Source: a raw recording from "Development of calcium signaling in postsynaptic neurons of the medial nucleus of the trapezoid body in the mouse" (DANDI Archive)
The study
The medial nucleus of the trapezoid body (MNTB) is an auditory brainstem relay of glycinergic neurons, each driven by a giant glutamatergic synapse, the calyx of Held. The authors imaged calcium in brainstem slices from mice aged one day to three weeks, spanning hearing onset at about day 12, during receptor agonists or trains of electrical stimuli.

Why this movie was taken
It is one of many recordings made to compare ages and stimuli; here a postnatal day 21 mouse (male in the metadata), electrical stimulation at 50 Hz. Widefield GCaMP fluorescence brightens as calcium rises. Left: fluorescence, not bleach-corrected, fixed contrast. Right: dF/F against each pixel's running 40 s median after removing a linear trend (black -2.1%, dark grey none, white +6.4%); slow or sustained changes are suppressed. Paired light and dark edges there suggest tissue movement; horizontal bands or uniform shifts may be optical. The clip runs 0 to 192.3 s in 97 frames, about 2 s apart, from every second raw frame of 31-223 of 240, binned 4x4. No motion correction. Stimulus times and scale are not recorded; orientation may be rotated or mirrored. Nobody selected it for its content, so it may be uneventful.

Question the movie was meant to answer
Does fluorescence in MNTB cells change during the recording with 50 Hz stimulation at this age, and if so where, when and by how much?

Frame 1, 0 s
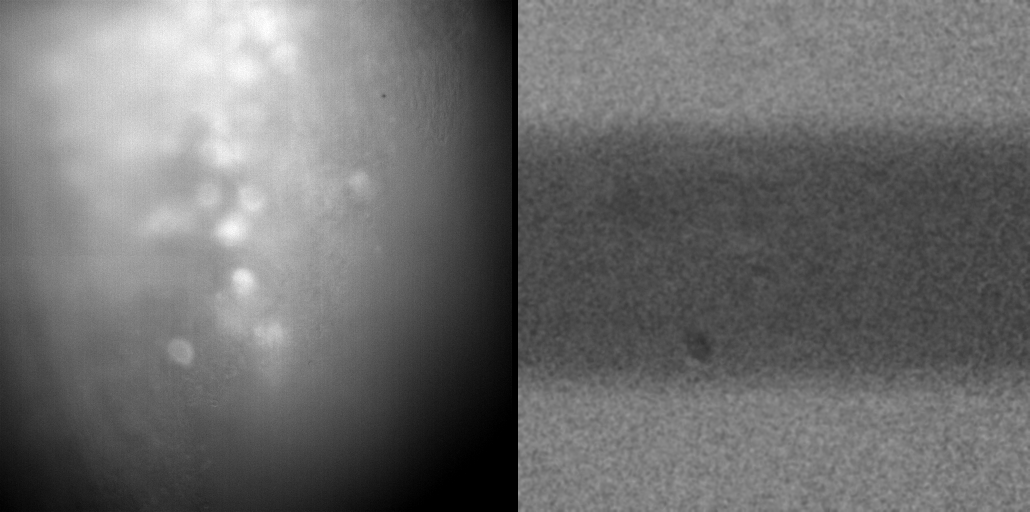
The MNTB's principal neurons are round glycinergic cells, each driven by one calyx of Held, which releases enough glutamate to fire its target almost spike for spike. Those spikes become timed inhibition for sound-localisation circuits. In such neurons, calcium can enter through glutamate receptors and voltage-gated channels or leave internal stores, while buffers, pumps and mitochondria limit and clear it. By three weeks, other work shows brief AMPA currents, fewer NMDA receptors and strong potassium currents, so 50 Hz should be an easy load. The experiment asks how much calcium still accumulates in the soma.

Here GCaMP marks a loose column of rounded somata, probably principal neurons, above blurred fluorescence from deeper cells and neuropil. The isolated neuron beside the column's lower end has a slightly dimmer centre, consistent with sensor kept out of the nucleus. Resting brightness mixes calcium with expression and focus, so the brightest cells need not be the most active.

No soma shows a clear positive transient now. The isolated neuron sits below its own running median in dF/F; its calcium may be lower than it soon will be, but a faint pale edge beneath it makes slight tissue movement equally plausible. The broad horizontal band crosses cells and empty tissue alike, so it is optical.

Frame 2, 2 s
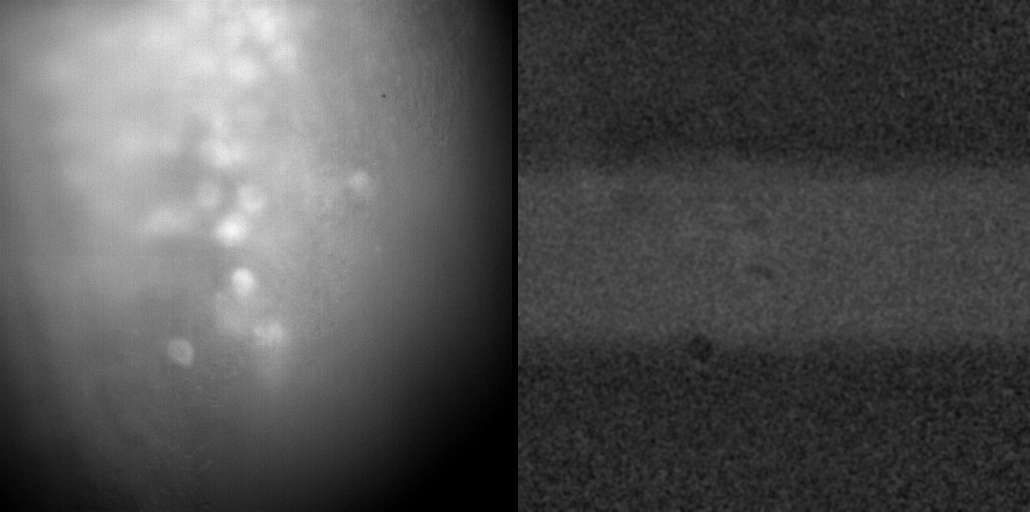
The MNTB neurons still look quiet: no soma rises above its surroundings, so there is no sign yet of a train driving calcium in faster than the cells clear it. The whole-field shift and the reversal of the band cross cells and empty tissue together, so they are illumination or camera effects rather than a fall in calcium.

The isolated neuron remains below its running median for a second sample, which makes single-frame noise unlikely. Its deficit now fills more of a rounded patch and the pale edge beneath it is fainter, slightly favouring a soma whose calcium is lower now than it will be over the next tens of seconds. Against that, the bright neuron higher in the column shows a thin dark crescent along one margin only. Calcium would be expected to change across much of a soma, so a one-sided rim probably reflects a small shift in position or focus, which could affect the isolated cell too.

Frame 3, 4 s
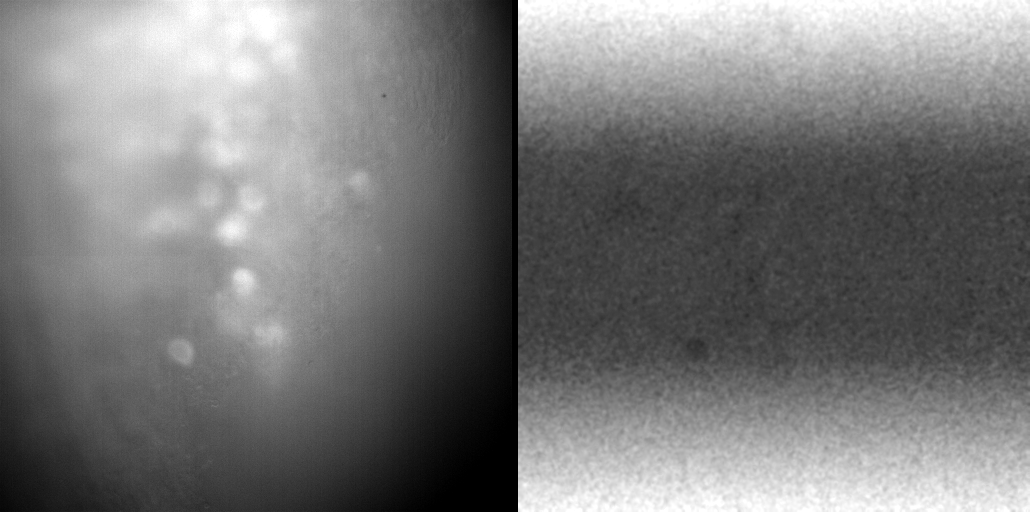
The MNTB neurons in the middle of the column still hold calcium near their running baseline, so any input is adding no more than they can buffer and extrude, or the train has not begun. The strong brightening at both ends of the field spans cells and cell-free tissue alike, so it is optical; it nearly saturates dF/F over the uppermost somata, where a small calcium rise could now be missed.

The isolated neuron remains below its median for a third sample, as a rounded, soma-sized patch. The bright neuron's one-sided crescent has faded, which fits a brief shift better than a calcium change. The isolated cell's deficit therefore looks more like a whole-soma difference, probably calcium lower now than it will be over the coming seconds. A slow focus drift could still produce it, and a cell sitting low is not yet a response: only a later rise would distinguish them.

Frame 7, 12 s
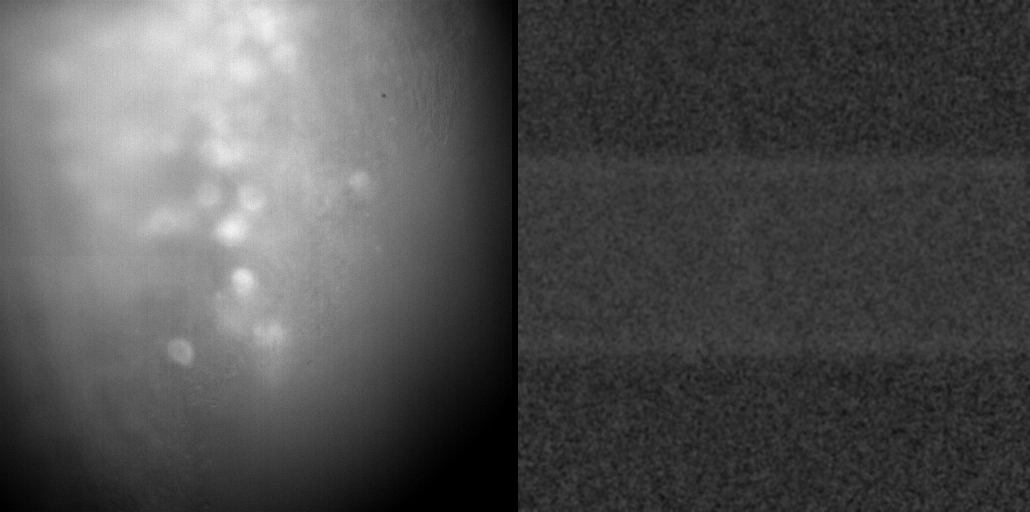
The isolated neuron beside the lower end of the column is brightening slowly, although dF/F seems to show it finished. Its soma-sized deficit there is clear at 4 s, faint at 6 s and gone by about 8-10 s, but that is partly the running median absorbing the change. Against neighbouring tissue its raw fluorescence has gained about 1.2% since 0 s and is still below the display's later notice. The gain fills the whole soma, the width of its edge does not change, and the column somata do not share it, so focus drift or a lamp change explains it less well than a small change in this one cell. Slowly rising resting calcium would do this; a response of the sensor to illumination could too. A gradual climb is unlike the fast rise that calyx-driven spikes should give.

The other MNTB neurons show no soma-shaped rise, including the uppermost ones now that the optical glare over them has gone. If a train reached these cells, any calcium it added was too small, too brief or too sustained for this display to show. It is equally possible that stimulation has not begun, or that the stimulated axons do not supply the cells in view.

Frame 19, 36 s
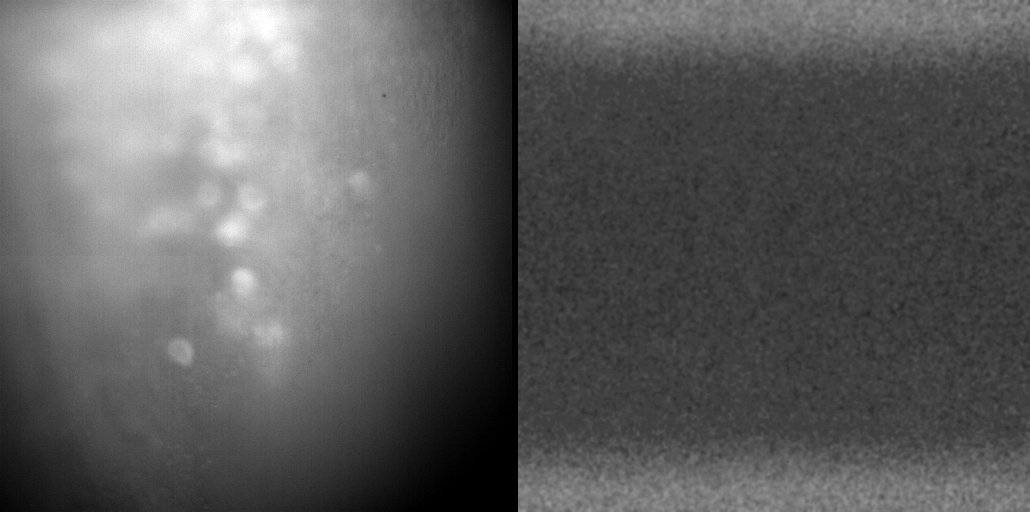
The isolated neuron goes on brightening and then levels off, which the running median hides. Against neighbouring tissue its raw fluorescence gains roughly another 1% between 12 and about 30 s and is steady by 36 s, making some 2.3% since the start. The column somata instead lose about half a percent over the clip so far, so the change belongs to this cell rather than to the illumination. The slow, saturating climb fits a small step to a higher resting calcium, or the sensor settling under light, better than a driven response; nothing here separates those two.

The other MNTB neurons stay quiet, with no soma-shaped calcium rise that persists. At 36 s almost the whole column lies in an even part of dF/F, and no cell stands out from the tissue around it. The broad brightening and dimming at both ends of the field crosses cells and empty tissue together, so it is optical; it still limits what can be said about the uppermost somata. Either no effective train has arrived, or these mature neurons keep any added calcium small or clear it between the sampled frames.

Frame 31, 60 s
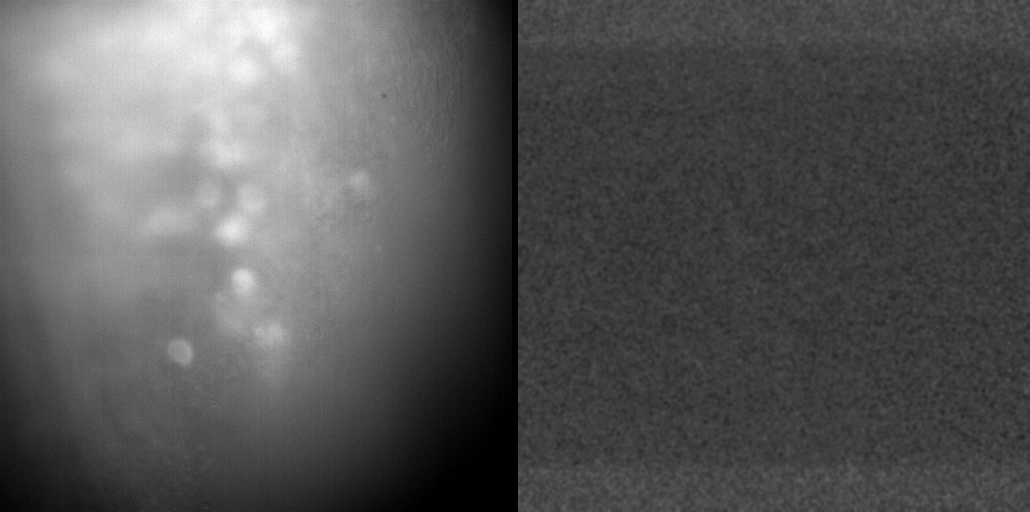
The MNTB neurons show no sustained calcium rise over these 24 s, and the column and isolated neuron are again close to their running baselines at 60 s. The strong dimming at both ends of the field at 44 s crosses cells and empty tissue alike, so it is not a fall in calcium, though it hides the uppermost somata at that moment.

At 48 s, faint pale patches appear near the upper margins of the bright neuron low in the column and the isolated neuron, and they are gone by 52 s. Calcium entering through channels across a soma should brighten much of the cell, so matching one-sided margins in separate cells more probably mean the slice shifted slightly than that both fired.

The somata also keep similar raw brightness, which argues against a large sustained load hidden by the running median. Small or brief calcium entry remains possible, but nothing here shows that the calyces were driven.

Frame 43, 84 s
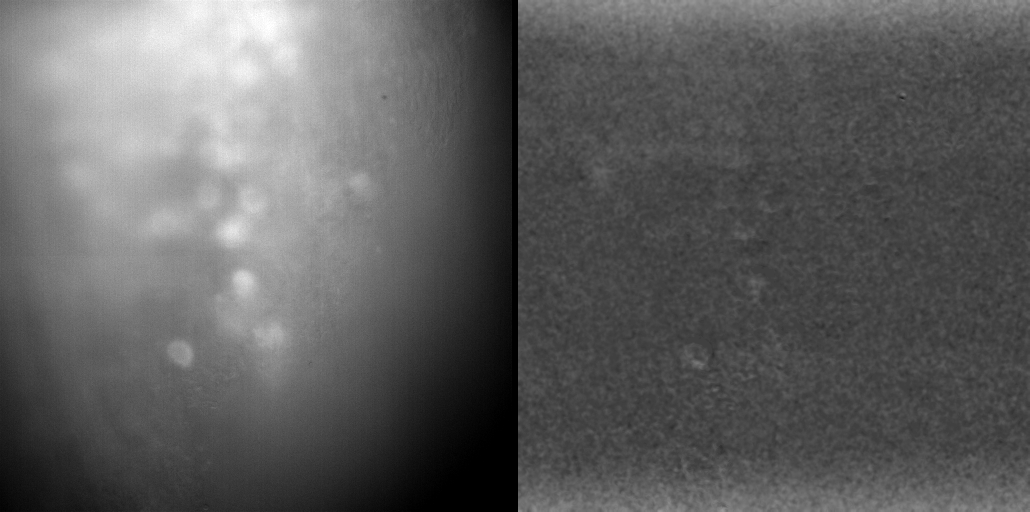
One blurred cell in the bright, hazy tissue beside the upper-middle column brightens sharply, the first credible sign of a calcium rise. Having crept up slightly beforehand, it gains about 3% against tissue on the same level between 76 and 80 s and holds that level at 84 s. It forms a rounded pale patch in dF/F and becomes more distinct in raw fluorescence, as expected if calcium entered faster than the cell could clear it. Its cause is unknown: synaptic drive, spontaneous activity or store release could each produce it.

The slice starts to move at the same time, so a deeper cell coming nearer focus remains a rival. At 76 s many cells and the texture between them show paired light and dark margins, and by 84 s the tissue has slipped by roughly a twentieth of a soma's width toward the column's lower end. With that slip allowed for, the hazy cell is the only cell that clearly changes, and the isolated neuron's edge is no softer, which weakens the focus account. The small, uneven patches at 84 s on the isolated neuron and two bright column neurons are explained by the slip.

The middle of the field also brightens by about 2% from 76 to 80 s, in proportion to brightness over cells and dim tissue alike, so it is probably optical, as is the deep dimming at both ends. A train exciting the whole column is not evident.

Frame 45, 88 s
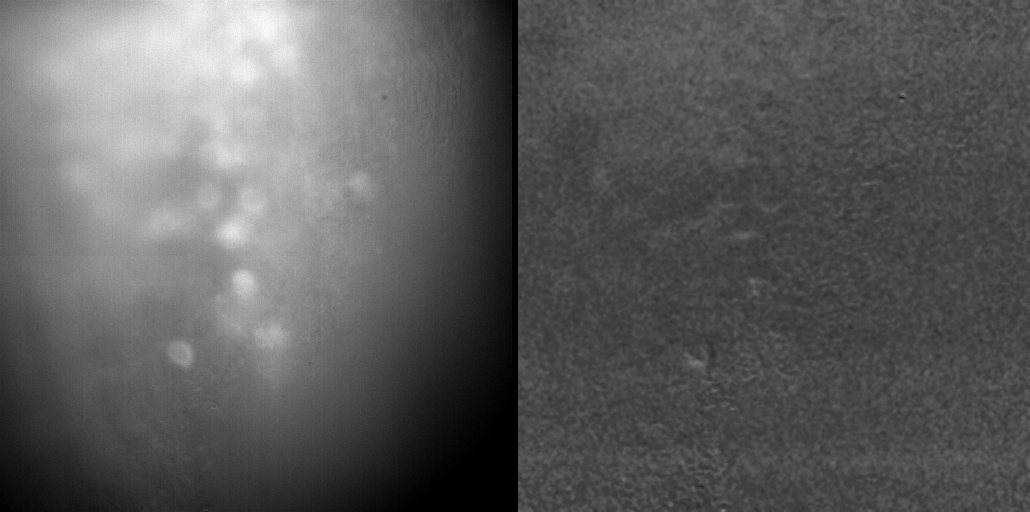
The blurred cell in the hazy tissue stays bright. Its pale patch in dF/F is smaller and fainter at 88 s than at 86 s, but its raw fluorescence against the tissue on the same level is unchanged from 80 to 88 s; the patch fades because the running median is catching up with a step. If calcium caused it, entry and removal have settled into a new balance instead of the cell clearing a burst, which points to prolonged entry, lasting store release or a cell losing its calcium control. A cell brought nearer focus and left there would also hold steady.

That rival keeps some weight because the slice is moving further. The column neurons develop thin streaks and crescents along their margins rather than filling in, the isolated neuron has a pale patch against a dark edge, and by 88 s the texture around and below it looks embossed. Calcium entering a soma would not emboss the tissue between cells.

The deep dimming at both ends at 86 s is optical. No column-wide response to the calyces is evident; whether the movement relates to stimulation cannot be told.

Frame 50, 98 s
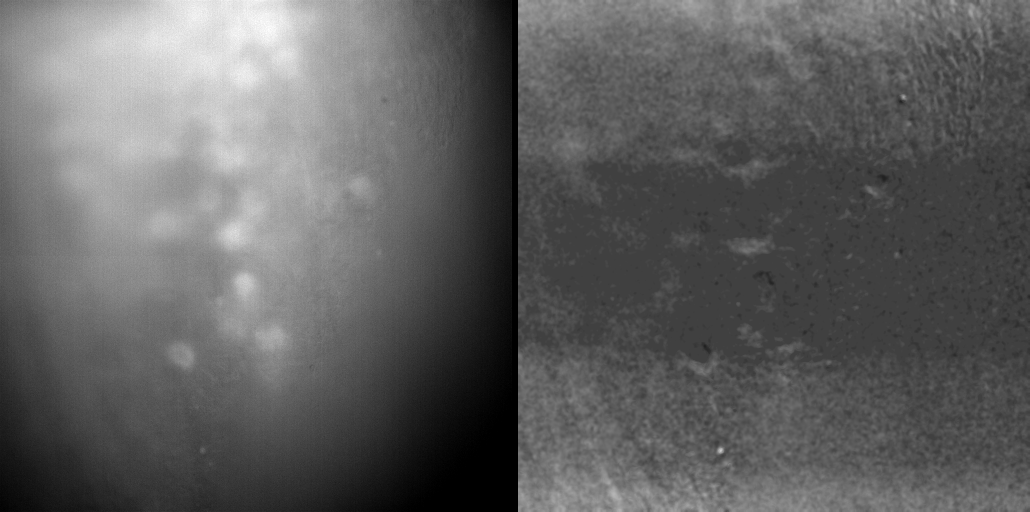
The slice lurches beneath the lens, carrying the MNTB neurons with it. By 92-94 s, somata along the column, the isolated neuron and the outlying cell beyond the column all gain a dark upper margin and a pale lower one. Calcium rising in separately driven neurons would not give them all the same edge polarity; their shared slip toward the column's lower end does, and it reaches about a sixth of a soma's width by 96 s. The plane changes too: the isolated soma loses its crisp rim and dimmer centre, and a small bright speck sharpens below it. Perfusion, settling or tissue swelling could be responsible; none can be singled out.

During the same seconds a second blurred cell brightens, next to the first hazy one on the side of the column's upper end. It gains about 5% against tissue on the same level between 90 and 96 s and appears as a pale patch in dF/F, while the first hazy cell stays bright and gains a little more. Two neighbours stepping up in turn could each be taking in calcium, perhaps because the moving tissue strained them. But the haze around them brightens by about 1% as well and focus is visibly changing, so deeper cells shifting toward the focal plane could explain this second step. The in-focus column neurons show no matching rise: they lose contrast. Any response to the calyces now would be hard to recognise.

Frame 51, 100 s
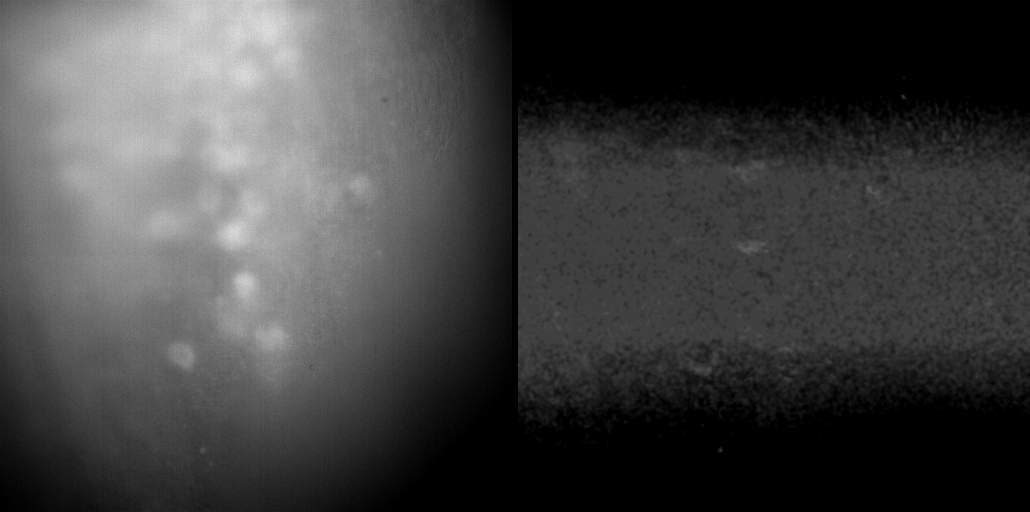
The MNTB neurons show no new calcium rise over these two seconds. The pale patches at the lower margins of a bright mid-column neuron, the isolated neuron and the outlying cell keep the places they held at 98 s, and all are weaker or no larger. Calcium in a filling soma would spread across it, so these one-sided remnants fit a slice that has stayed displaced, with the running median still absorbing the new position.

The two blurred cells in the hazy tissue keep the brightness they gained, so neither is clearing a brief calcium load. The small bright speck below the isolated neuron keeps its contrast too; it is far smaller than a soma and appeared with the shift, so its persistence points to changed position or focus.

The deep dimming at both ends crosses cells and empty tissue alike and is optical; it leaves the uppermost somata unreadable. The middle of the column is flat in dF/F partly because the whole field is dimming steadily through its own median, so flatness alone does not prove quiet; but those somata change by only about 0.2% against their surroundings. Any calcium from calyx-driven spikes there is too small or brief to register, or no effective train is arriving.

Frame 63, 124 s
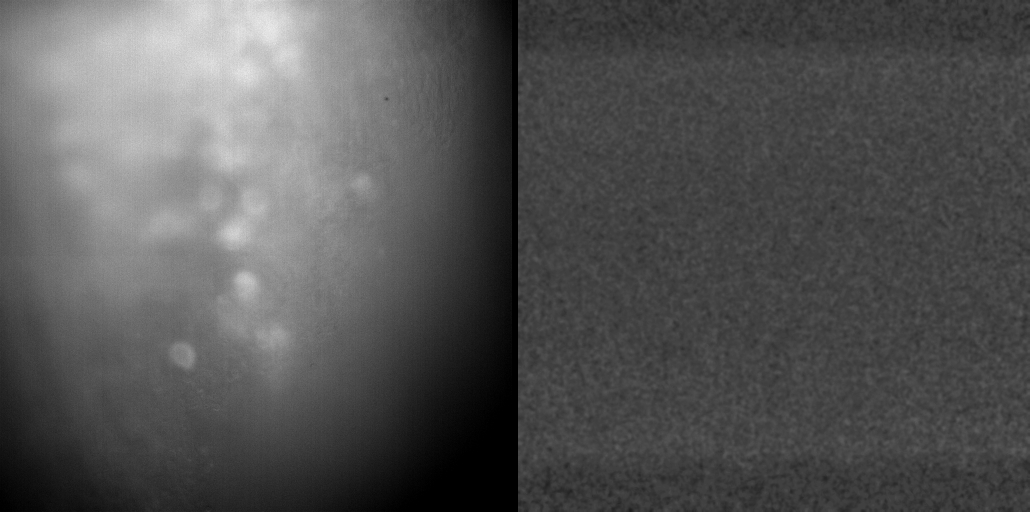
The MNTB neurons are quiet, and the slice now only creeps. The pale lower-margin remnants fade by 104 s and are gone by 108 s, leaving no soma-shaped change in dF/F. From 116 to 124 s the end-of-field fluctuations are weak enough that nearly the whole column can be read, including most of the uppermost somata, and none rises above the grain.

In raw fluorescence the isolated neuron regains a crisper rim and dimmer centre, and the small bright speck below it dims. The tissue recovers only about a fifth of its slip toward the column's lower end and drifts sideways meanwhile, so focus is largely restored at the isolated neuron but position is not.

The two blurred cells in the hazy tissue nevertheless stay bright, the second even gaining slightly. A focus change shared with the isolated neuron should have reversed with it, which leaves lasting calcium elevation in two cells more credible, although a tilt of the slice could keep them nearer focus.

Cells and surrounding tissue dim together by about 3%, so there is no large sustained calcium load shared by the somata. Strong buffering and extrusion could keep a 50 Hz response below detection at this age, but so could an ineffective or absent train; this quiet interval cannot separate them.

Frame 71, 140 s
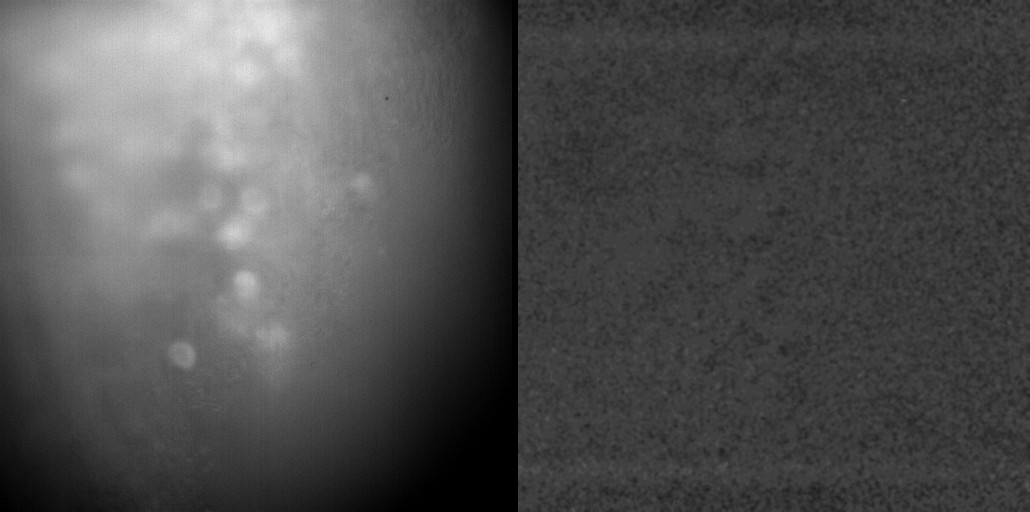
The MNTB neurons of the column remain quiet for another 16 s: none brightens as a filled, rounded patch. The mid-column cells, which stay readable throughout, hold close to their running baselines, and raw brightness shows no shared climb that the median might have hidden. The deep dimming at 138 s is optical, crossing cells and empty tissue together, and recovers by 140 s; it hides the uppermost somata and largely the isolated neuron for that sample only.

At 140 s, faint dark flecks lie near an upper-middle column neuron and by the margins of the isolated neuron and a lower one. They barely exceed the grain and do not fill the cells, so a slight position or focus change is likelier than a calcium fall.

Continued flatness on nearly still tissue makes a large, slow-clearing calcium load improbable in these cells. It still cannot show whether the calyces fired and the neurons handled the calcium, or were never driven. The two blurred hazy cells keep their raised brightness, as a lasting change in calcium or in depth would.

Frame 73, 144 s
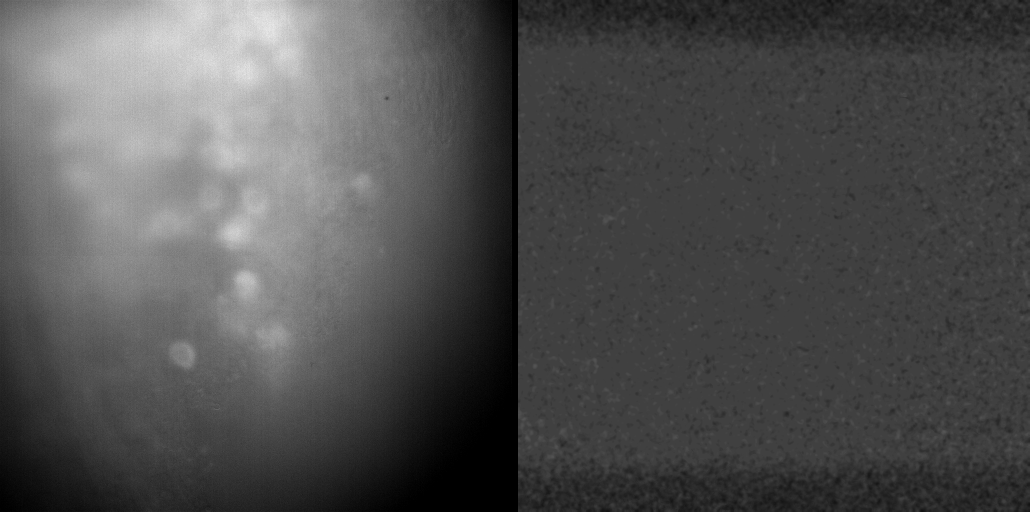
The MNTB neurons show no calcium rise over these four seconds: the mid-column somata hold their running baselines throughout, and by 144 s nearly the whole column except its uppermost cells lies in an even dF/F field with no filled, rounded patch. The deep dimming of both ends at 142 s, largely gone two seconds later, crosses cells and empty tissue alike, so it is optical. It hides the uppermost somata and encroaches on the isolated neuron, where a brief rise in that sample could be missed.

A few dark flecks remain at 144 s along the lower margins of the isolated neuron and a bright mid-column neuron. Staying at the edges rather than filling the somata, they fit a slight residual shift or focus change better than calcium extrusion, though they barely exceed the grain.

The quiet adds little to the main question: small, quickly cleared calcium entry and absent calyx drive would look the same here.

